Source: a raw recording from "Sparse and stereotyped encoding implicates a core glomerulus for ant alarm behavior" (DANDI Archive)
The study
The authors image odour-evoked calcium responses in the antennal lobe, the brain's first smell centre, of living clonal raider ants (Ooceraea biroi). They ask how alarm pheromones are represented across its glomeruli, and how alike this is between individuals.

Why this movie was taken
It is one of many recordings, each of one ant given one odour (alarm pheromone, general odorant or paraffin oil control); it was not chosen for what it shows and may be uneventful. A worker 97-104 days into adulthood gets 48% 4-methyl-3-heptanone, an alarm pheromone, from 2.3 to 7.3 s. Olfactory sensory neurons express GCaMP6s (brighter when calcium rises); their axons end in the glomeruli. Two-photon imaging of the right antennal lobe; up is lateral, right anterior, though the picture may be rotated or mirrored. 40 volumes, about 1.2 s apart, 0-47.18 s; 0.385 µm per pixel. Left: fluorescence, dim planes brightened. Right: largest rise over the first two volumes, black 0% or less to white +170%; falls are not shown. Both panels project 8 of 33 planes (35-140 µm deep, 15 µm apart), so depth is lost. Sideways shifts were corrected per plane; remaining movement or depth drift can cause speckle, patches or bright edges on the right.

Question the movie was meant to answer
Does calcium change in the antennal lobe around the odour pulse, and if so where, when and for how long?

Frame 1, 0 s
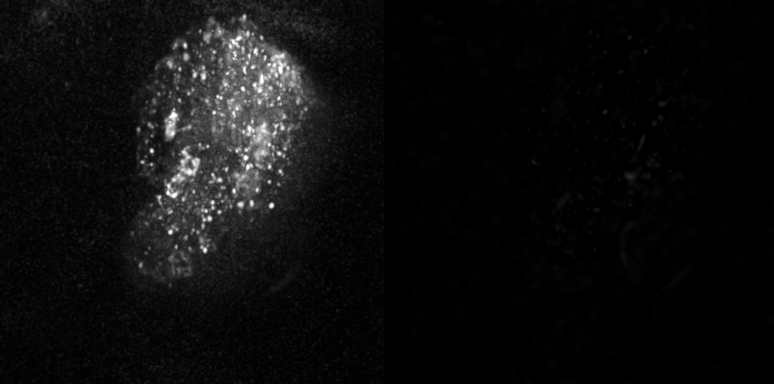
The antennal lobe of this worker ant is at rest, with its sensory axons holding baseline calcium before any odour arrives. Olfactory sensory neurons have their cell bodies in the antenna, where odorant receptors detect volatiles, and they send axons into the lobe. In insects generally, axons of neurons with the same receptor converge on one glomerulus, where they synapse onto projection neurons and local interneurons, so an odour becomes a spatial pattern of active glomeruli. Only the sensory axons carry GCaMP6s here, so the signal reports input to the lobe: spikes open calcium channels in the terminals, and the indicator brightens.

Resting fluorescence already outlines the lobe, with a dense, diffusely labelled mass, a few larger, ring-like or clumped structures that are probably glomeruli, and many bright puncta. The puncta may be axonal swellings or indicator aggregates; brightness alone does not mark them as active.

The change map is almost empty, which is partly expected because this volume belongs to its own baseline. Its faint specks and streaks fit noise or slight movement. From 2.3 s, 4-methyl-3-heptanone will test which glomeruli receive alarm-pheromone input, how strongly and for how long.

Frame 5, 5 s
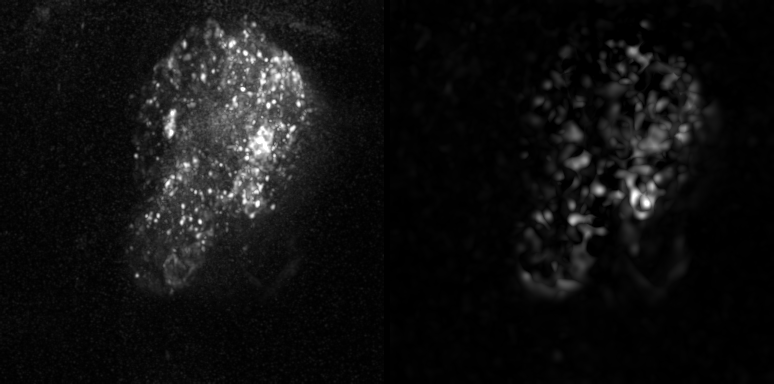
Calcium probably begins to rise in sensory axon terminals at one edge of the main mass after the pheromone arrives, but the lobe moves in the same seconds, so the onset is blurred. The map stays nearly empty through 2 s. At 4 s a compact rise appears at that edge, away from the ring-like clumps. Its timing fits receptor activation and calcium entry, but it lies about 4 µm from a bright punctum, and crescents along the lobe tip brighten in the same volume. A labelled edge sliding outward could produce it, so on its own it is weak evidence for input.

By 5 s the rise appears lobe-wide, but the puncta have rearranged, the central ring-like clump has largely disappeared, and the ring near the tip looks larger. Tissue shifting in depth explains that better than calcium, so the scattered speckle is not evidence of broad recruitment. Two diffuse clumps along the candidate edge, probably glomeruli, stand out. The one beside the 4 s spot holds a soft rise of about 40%, and its neighbour, farther from the tip, brightens by at least a third in the fluorescence itself. Real input and a change of depth could both contribute. The ant may have moved in reaction to the alarm odour, but that is a guess.

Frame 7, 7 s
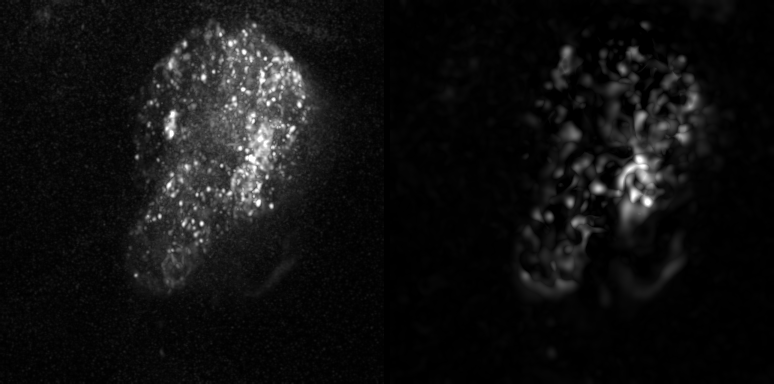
The pheromone is still on, and calcium probably climbs in the sensory terminals of the clump at the edge of the main mass. The soft rise inside it grows from about 40% at 5 s to 65% at 6 s and 105% at 7 s. Over these volumes the puncta through the rest of the lobe keep nearly the same arrangement, so a second large shift of the whole lobe does not explain the growth. Receptor-driven spiking and calcium entry, perhaps in one or a few neighbouring glomeruli, fit it better. The neighbouring clump that flared at 5 s is already dimming slightly.

Movement still colours the picture at 7 s. A curved rim appears, a patch spills past the lobe border, the tip crescent returns, and a faint band of tissue outside the lobe has brightened and shifted, so the rim and spill are probably displaced edges. Most scattered patches show no common rise. A pair of small patches in the main mass, nearly 20 µm farther from the tip, does build up with the clump, which makes them further candidate inputs. Lobe-wide recruitment remains unsupported. Whether these sites fade after the odour ends at 7.3 s will help separate input from movement.

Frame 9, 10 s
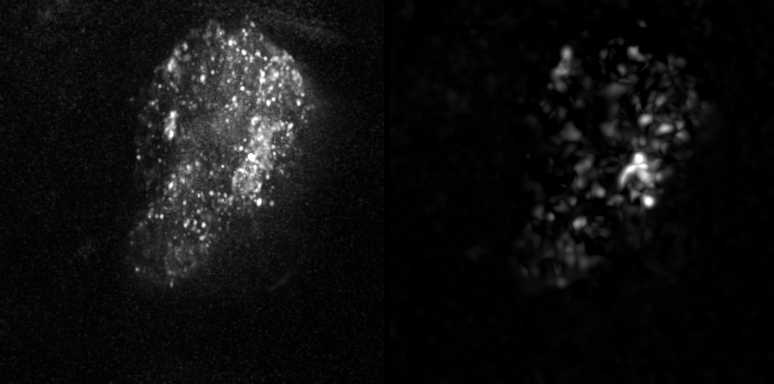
The sensory terminals at the candidate input site hold their raised calcium for the first seconds after the pheromone ends at 7.3 s. The soft rise inside the clump stays near 115% at 8 and 10 s, about the level at the end of the pulse, although its lower part weakens slightly by 10 s. Lingering odour and the slow decay of GCaMP6s could both prolong the signal, so persistence does not show continued firing. The neighbouring clump, which flared at 5 s, keeps dimming steadily.

The tissue also settles by 10 s: the band outside the lobe, the tip crescent and the spill past the lobe border largely fade, while the soft signal remains. That supports local sensory input over movement alone. Still, the two brightest spots match bright puncta, and the curved rim disappears at 8 s and returns at 10 s, so spots and rim may partly reflect structures shifting in depth. The softer signal between the spots is better evidence for calcium. The pair of patches in the main mass stays raised, and a patch on the opposite margin, near the end away from the tip, has grown over the same seconds. A few separate sites may therefore share this time course, though edge movement could contribute.

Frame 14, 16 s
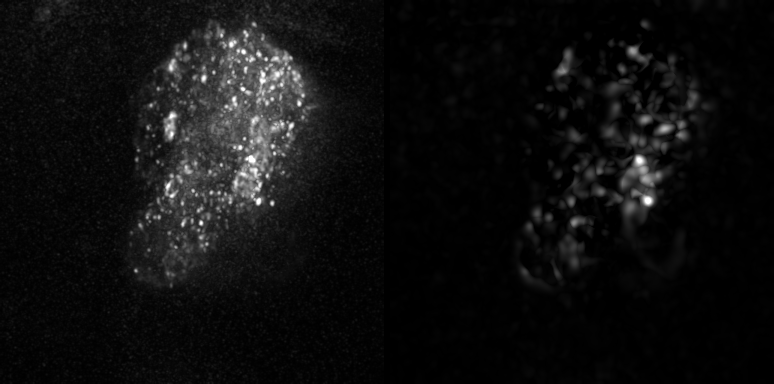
Calcium in the sensory terminals at the candidate input site has probably begun to fall, but slowly and unevenly. From 11 to 13 s the curved rim is gone and the soft rise between the two bright spots drops from about 115% to 70-85%, which fits slowing spikes, calcium clearance and GCaMP6s decay. At 15 s a broad glow refills this space to about 105%, then thins to 80% by 16 s. Lingering odour or renewed spiking could do this, but so could a glomerulus moving back into the imaged planes. The band outside the lobe brightens at 11-12 s, fades and faintly returns at 16 s with the tip crescent, so the tissue is still shifting. The neighbouring clump that flared at 5 s is back at its starting fluorescence by about 12 s.

The two spots on puncta barely change almost 9 s after odour offset, and the pair in the main mass also stays raised. A fixed pattern can come from tissue lastingly offset from its baseline position. It can also come from slow clearance: in other recordings of the same odour at this dose, glomeruli stay bright well past 16 s, and in fruit flies sensory axons can also give responses that outlast an odour [PMC5960692]. Persistence alone therefore cannot decide between them here.

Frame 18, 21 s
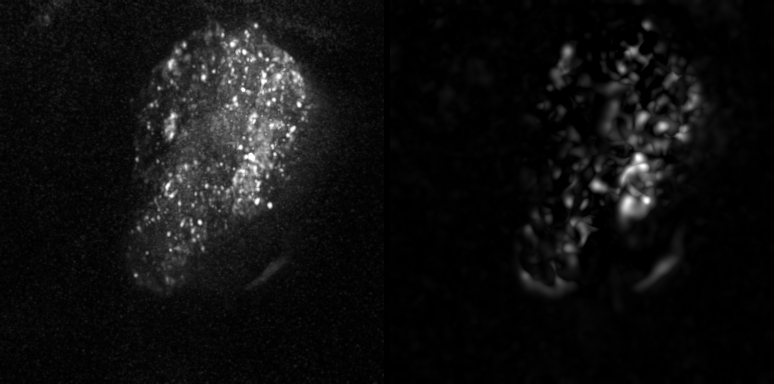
The lobe is displaced again while sensory calcium at the candidate input site probably remains raised, so the flare here is movement on top of a slow response, not clearly a new wave of input. No pheromone has been delivered for 12 s when the curved rim, absent at 17-18 s, flares within one volume at 19 s. By 21 s it has dimmed while a broad patch below it swells past the lobe border. The unrelated band outside the lobe returns at 17 s, fades, then peaks at 21 s with the tip crescent. These do not rise in perfect step, perhaps because planes are scanned one after another and a brief movement catches only some.

The 7 s surge combined the same rim, spill, band and crescent, so movement probably explains those parts of it too. At 18 s, when these features are faint, the two spots and a patchy signal between them remain, at roughly 90% against 115% at 10 s. A lasting tissue offset could hold such a signal up. A slow return of terminal calcium fits at least as well, because another glomerulus-sized response to this odour, in the same ant's other recording, is also still raised this long after the pulse. Renewed spiking cannot be excluded.

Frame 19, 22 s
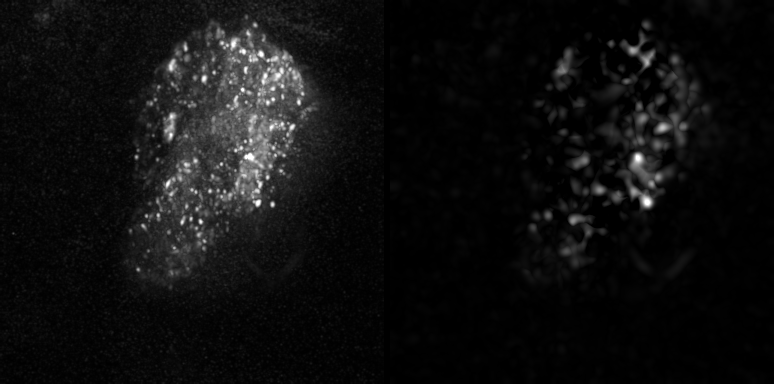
The lobe springs back toward its earlier position, and the extra signal of the last few seconds goes with it, so the 19-21 s flare was most likely tissue displacement rather than a second wave of sensory input. Within one volume, about 1.2 s, the curved rim and the swelling past the lobe border vanish, while the tip crescent almost disappears and the band outside the lobe dims to two faint arms. GCaMP6s usually loses a strong calcium signal more gradually. The joint loss, which includes tissue outside the lobe, also points to a shared mechanical cause, perhaps a muscle contraction or a shift of the brain in the head capsule.

The two spots on puncta remain, with a softer oblique streak running from the upper one toward the lower. About 15 s after odour offset, the soft signal between the spots is near 60%, roughly half its value at 10 s. Calcium still clearing from sensory terminals could hold it there, and a lasting offset from the baseline position could add to it.

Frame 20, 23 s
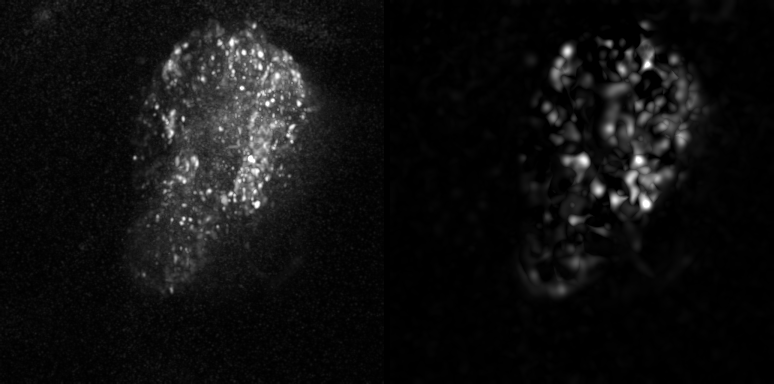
The lobe shifts again, probably in depth, so the return toward its earlier position at 22 s was brief, and the rise now scattered across it is unlikely to be new sensory input. Within one volume, nearly 16 s after the pheromone ended, bright patches appear through the main mass and the tip crescent returns. The labelled axons themselves are rearranged: a ring-like clump, probably a glomerulus, comes into view midway along the lobe, close to where the central ring was lost at 5 s, while many puncta between it and the tip fade or change place. It may be part of the same glomerulus sliding back into an imaged plane. Widespread calcium entry should brighten terminals where they lie, not exchange one set of structures for another.

The band outside the lobe stays faint, unlike at 19-21 s, so this displacement may differ in direction or affect other planes. At the candidate input site, the two spots on puncta persist, but the oblique streak between them breaks into a short curved ridge and separate patches. That abrupt change of shape fits moving tissue. The average signal there is still about 80%, however, so slowly clearing calcium could lie beneath it.

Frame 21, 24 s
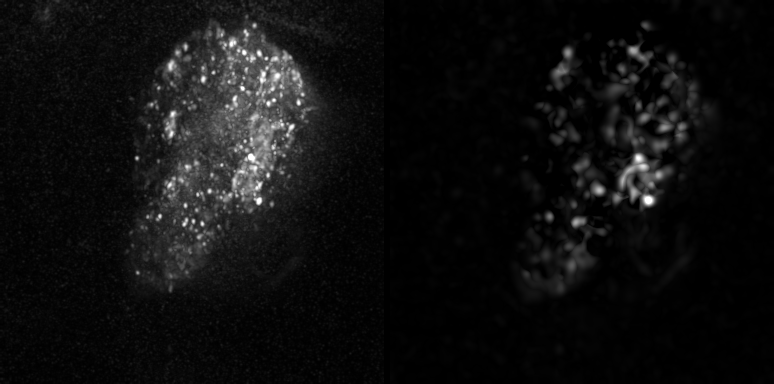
The lobe moves back part of the way from its 23 s displacement, and the scattered rise subsides with it, supporting tissue movement rather than broad sensory activation. Within one volume, the sensory-axon puncta between mid-lobe and tip reappear, the ring-like clump that had just come into view is lost again, and patches through the main mass mostly dim. Terminals clearing calcium would fade in place, without this exchange of structures.

At the candidate input site, the short ridge becomes a smooth arc around part of a rounded clump, probably a glomerulus, between the two persistent spots. Sensory terminals often concentrate in the outer shell of insect glomeruli, so real input could form such a rim. However, the arc reappears about 17 s after the pheromone ended, as the tissue moves, and earlier came and went between volumes, so its shape is more likely a labelled edge offset from its baseline position. The signal averaged over the clump has changed less than the arc, at about three quarters of a doubling, and could still include calcium clearing from terminals. The faint band outside the lobe suggests that recovery is incomplete.

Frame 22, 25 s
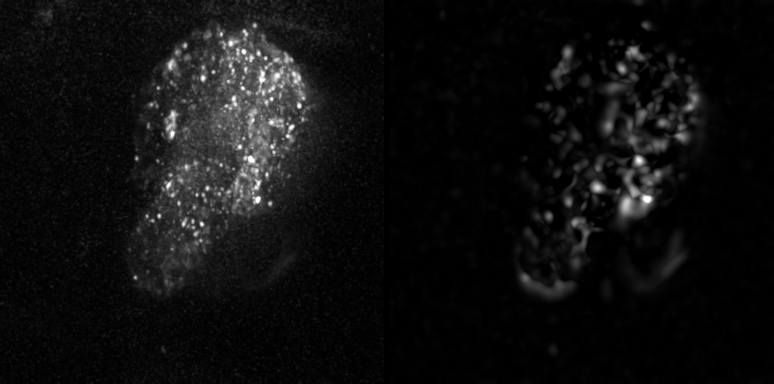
The lobe is displaced again about 18 s after the pheromone ended, and it takes up a position similar to that at 21 s, so the new brightening is probably moved tissue rather than renewed sensory input. Within one volume a broad, soft patch swells past the lobe border below the lower persistent spot, the tip crescent returns, and the band outside the lobe brightens into two arms. This repeated combination suggests a recurring movement along a similar path, perhaps from muscle contractions in the head or haemolymph pumping, though neither is visible here.

At the candidate input site, the smooth arc seen at 24 s breaks down to a short oblique ridge as the rounded clump becomes less distinct. Sensory terminals in a glomerular shell would not be expected to lose calcium so abruptly while tissue just beside them gains it; an edge sliding out of its earlier position explains both changes. Beneath these swings the soft signal has now fallen below half of its 7-10 s level, which fits terminals slowly clearing calcium, although part of this drop is probably the displacement. The spots on puncta stay.

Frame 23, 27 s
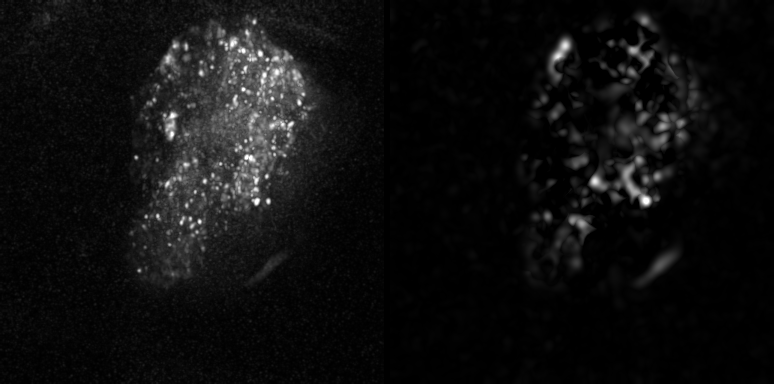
Calcium at the candidate input site has probably fallen far by now, almost 20 s after the pheromone ended: the soft signal between the spots is near a quarter of its 7-10 s level, and the upper spot, which had held since 7 s, dims within one volume from roughly 120% to 70%. The lower spot does not change, so general fading of the indicator does not explain the difference.

The lobe meanwhile leaves its 25 s position but shifts into a different one instead of returning to baseline. The soft patch past the lobe border disappears and the tip crescent almost vanishes, while the band outside the lobe sharpens into one stronger streak. A curved ridge also brightens along the opposite margin, near the end away from the tip, as expected if that edge slid outward. My 25 s idea of one recurring path now looks too simple, because the band can strengthen without the spill and crescent; different planes probably move differently.

The oblique ridge at the candidate site becomes broader and more continuous even as the average signal falls. A ridge that strengthens this late, amid such shifts, is more likely a displaced glomerular edge. The same shift may also have carried the upper spot partly out of the imaged planes.

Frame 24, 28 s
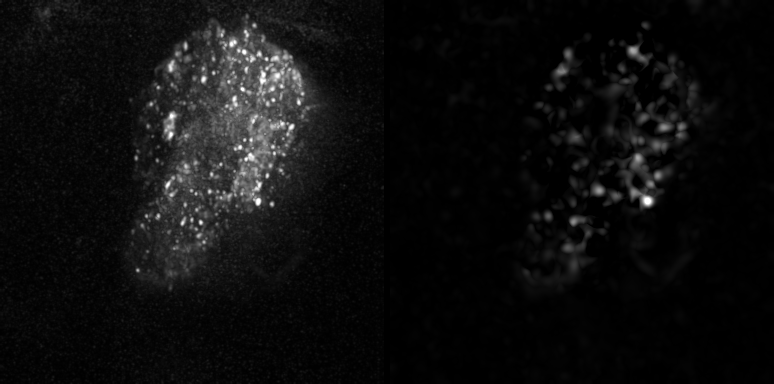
The lobe slips back from much of its 27 s displacement, about 21 s after the pheromone ended, and the rises at its edges go with it. Within one volume the curved ridge on the margin opposite the candidate site breaks into dimmer pieces, and the streak outside the lobe fades to two faint arms. This joint loss, inside and outside the labelled axons, supports a sliding edge over sensory calcium. Small patches remain across the main mass, so the tissue has probably not returned fully to baseline.

At the candidate input site, the broad oblique ridge thins and opens into a weak loop around a dark centre, while the rounded clump there, probably a glomerulus, becomes more distinct. Terminals in a glomerular shell could give such a loop if they held residual calcium, but its abrupt change of shape points to a shifted outline. The lower persistent spot stays bright on its punctum while the ridge beside it weakens, so the spot still says little about firing.

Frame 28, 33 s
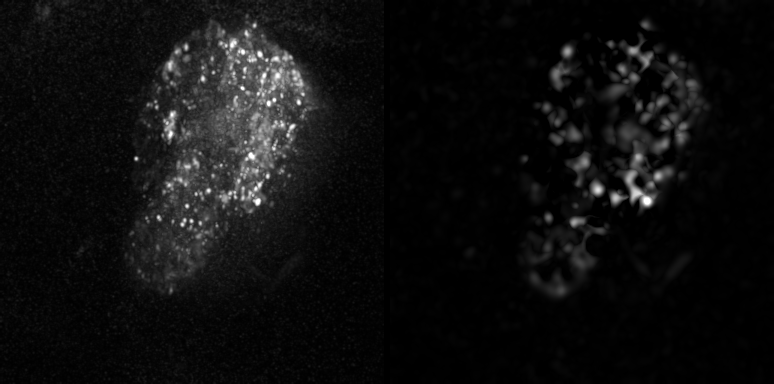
The lobe briefly settles, then is displaced twice in different ways, so the stronger rises by 33 s, about 25 s after the pheromone ended, are probably moved tissue rather than renewed sensory input. At 30 s the band outside the lobe nearly vanishes. One volume later it flares together with the tip crescent and a soft spill past the border, the 21 and 25 s combination. So one movement probably does recur, among others. By 33 s the spill has gone and the band has dimmed, but puncta toward the tip rearrange and a rounded outline emerges there, suggesting a shift in depth.

At the candidate input site, the ridge switches sides of a dark centre: an oblique streak at 30 s, as at 22 s, becomes a curved rim on the opposite side at 31 s, strongest at 33 s. Terminals clearing calcium would not trade places this way; a sliding glomerular outline could. The streak's return in quieter volumes suggests a stable offset, though residual calcium remains possible.

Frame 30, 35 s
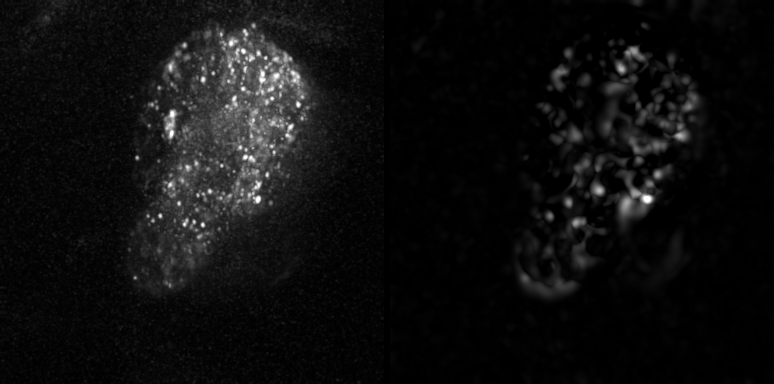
The lobe swings once more into the position it took at 21, 25 and 31 s, now almost 28 s after the pheromone ended, so the new brightening is probably moved tissue rather than sensory input. At 34 s the band outside the lobe dims. Within one volume it returns as a broader streak, together with the tip crescent and a soft spill past the border beside the lower spot. These recurrences come roughly 4-6 s apart, which hints at a repeated body movement such as muscle contraction or haemolymph pumping, but the spacing is too uneven to identify it. They also show that the similar spill at 7 s need not have depended on the odour.

At the candidate input site, the curved rim briefly splits into nested arcs around the dark centre, then shrinks to a weak oblique ridge. One glomerular outline offset differently in neighbouring planes could give such arcs; calcium clearing from terminals would not. The lower spot barely changes through all this.

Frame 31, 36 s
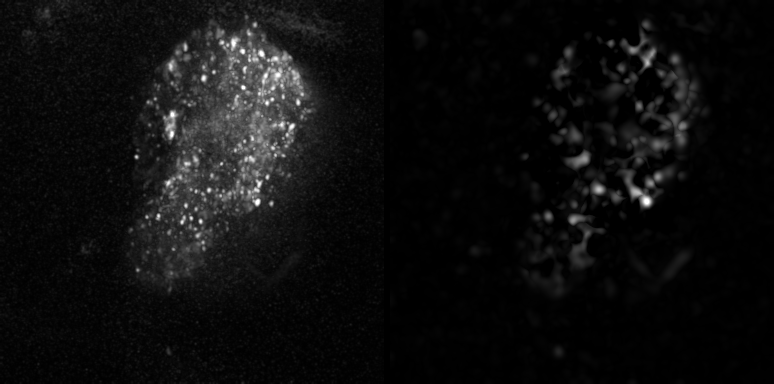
The lobe leaves the 35 s position within one volume but settles into another offset rather than at baseline, almost 29 s after the pheromone ended. The soft spill past the border and the tip crescent vanish together, too abruptly for GCaMP6s decay after a strong calcium signal. Meanwhile a faint curved rise appears along the lobe margin on the candidate site's side, a branched patch forms at the end away from the tip, and tissue outside that end also brightens. The band outside the lobe persists as two arms. Sensory firing would not brighten labelled margins and surrounding tissue together, so this part of the lobe has probably shifted outward or in depth.

At the candidate input site, the oblique ridge keeps its shape and place beside the lower persistent spot while the adjacent spill disappears. The ridge and spill therefore probably have different origins: the spill follows the recurring movement, whereas the ridge fits a more lasting tissue offset, with a little residual calcium still possible.

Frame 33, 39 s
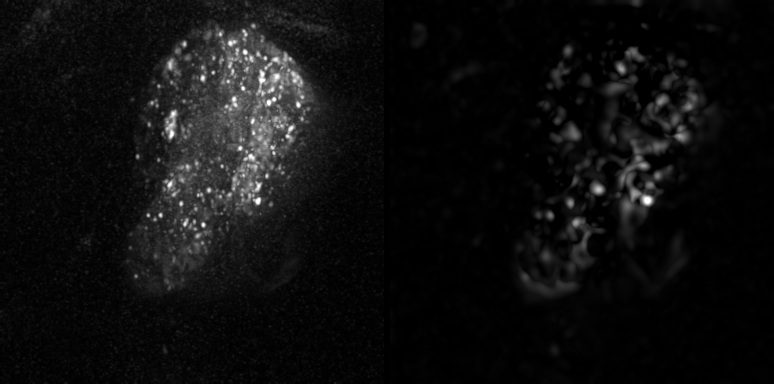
The lobe settles for one volume and then swings back into its recurring displaced position, so the rise at 39 s, almost 32 s after the pheromone ended, is probably moved tissue rather than fresh sensory input. At 38 s the band outside the lobe nearly disappears. One volume later its two arms return with the tip crescent and the soft spill beside the lower spot, about 4 s after the same set at 35 s. A faint streak of tissue beyond the opposite side of the lobe also brightens, which firing in the sensory axons would not explain.

At the candidate input site, the oblique ridge breaks into pieces at 38 s, then reforms as nested arcs curving around a dark centre while the labelled clump there, probably a glomerulus, becomes more distinct. The ridge is thus less stable than I suggested at 36 s. Its outline follows the tissue's position, although a little residual calcium cannot be excluded. Only the lower spot on its punctum remains nearly constant.

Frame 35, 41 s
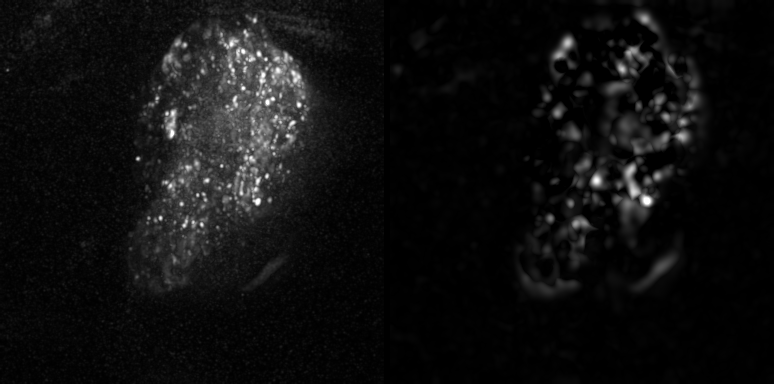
The lobe stays displaced about 34 s after the pheromone ended, and its margins shift further, so the stronger rises are probably moved tissue rather than renewed sensory input. Brightening spreads along the margin on the candidate site's side, and a rim forms around a dark spot at the opposite margin, near the end away from the tip. Meanwhile, the band outside the lobe sharpens into a streak visible in the fluorescence itself. The soft spill weakens at 40 s and returns at 41 s while the tip crescent persists, so these features are not tightly coupled; neighbouring planes probably move differently.

At the candidate input site, the nested arcs collapse into one oblique ridge within a volume, then the ridge thickens. The soft signal that filled the clump during the response is nearly gone, so this change of shape is most likely a sliding glomerular outline. A faint, rounded glow in the main mass is clear again, as it was at 27 and 33 s. It is no brighter now than then, and the fluorescence around it is lower than at the start. Spontaneous input is possible, but a depth shift in one of the overlapping planes is likelier.

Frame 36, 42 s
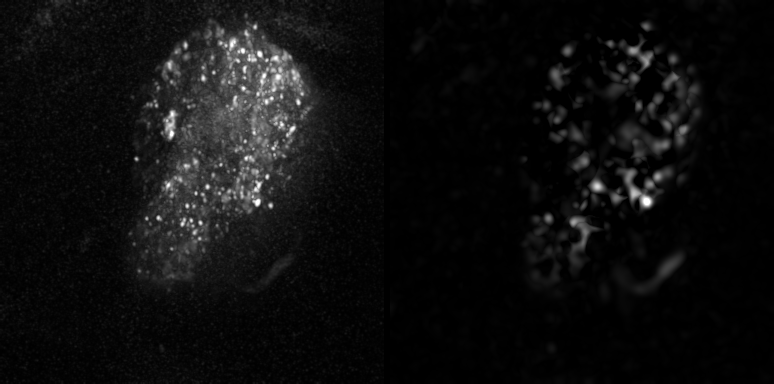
The lobe slips back from part of its displacement about 35 s after the pheromone ended, and the edge rises fade with it, so they were most likely moved tissue rather than sensory calcium. Within one volume, the soft spill beside the lower spot and the tip crescent vanish, the rim around the dark spot on the opposite margin shrinks to a patch, and the margin on the candidate site's side dims. The band outside the lobe remains as a thinner, curved streak, and a branched patch strengthens toward the tip, so recovery is uneven.

At the candidate input site, the oblique ridge survives the loss of the spill, gaining only a small hook at its upper end. As at 36 s, the ridge and spill therefore behave separately. A lasting offset still explains the ridge best, though residual calcium in sensory terminals remains possible. The rounded glow in the main mass also persists, slightly dimmer, so it depends less on this movement than the edges do; slow spontaneous input or a stable depth offset could sustain it.

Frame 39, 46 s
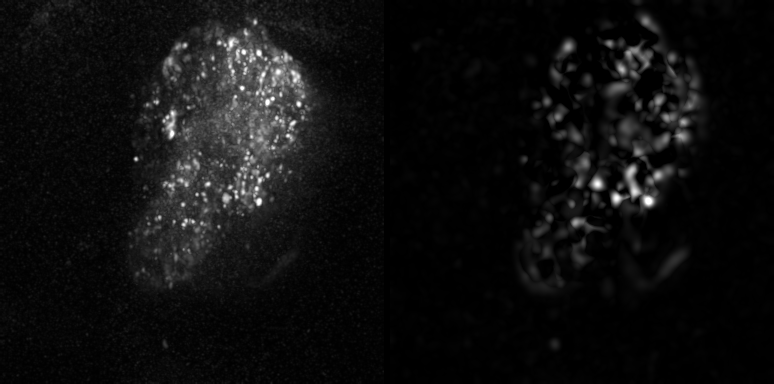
The lobe is displaced twice in different ways, so the widespread rise at 46 s, almost 39 s after the pheromone ended, is probably shifted tissue rather than renewed sensory input. At 44 s the tip crescent, the soft spill and a stronger band outside the lobe return together; by 45 s the crescent and spill have largely gone. One volume later, patches brighten across the main mass and a streak appears at the end away from the tip. Puncta rearrange and the large clump on the margin opposite the candidate site shrinks, which favours a depth shift.

At the candidate input site, the oblique ridge loses its hook and brightens as a neighbouring patch sharpens. Sensory terminals could hold residual calcium, but such a late gain is more likely displacement. The rounded glow fades at 45 s, then strengthens with the scattered patches, so it is less independent of movement than I suggested at 42 s. Spontaneous input remains possible.

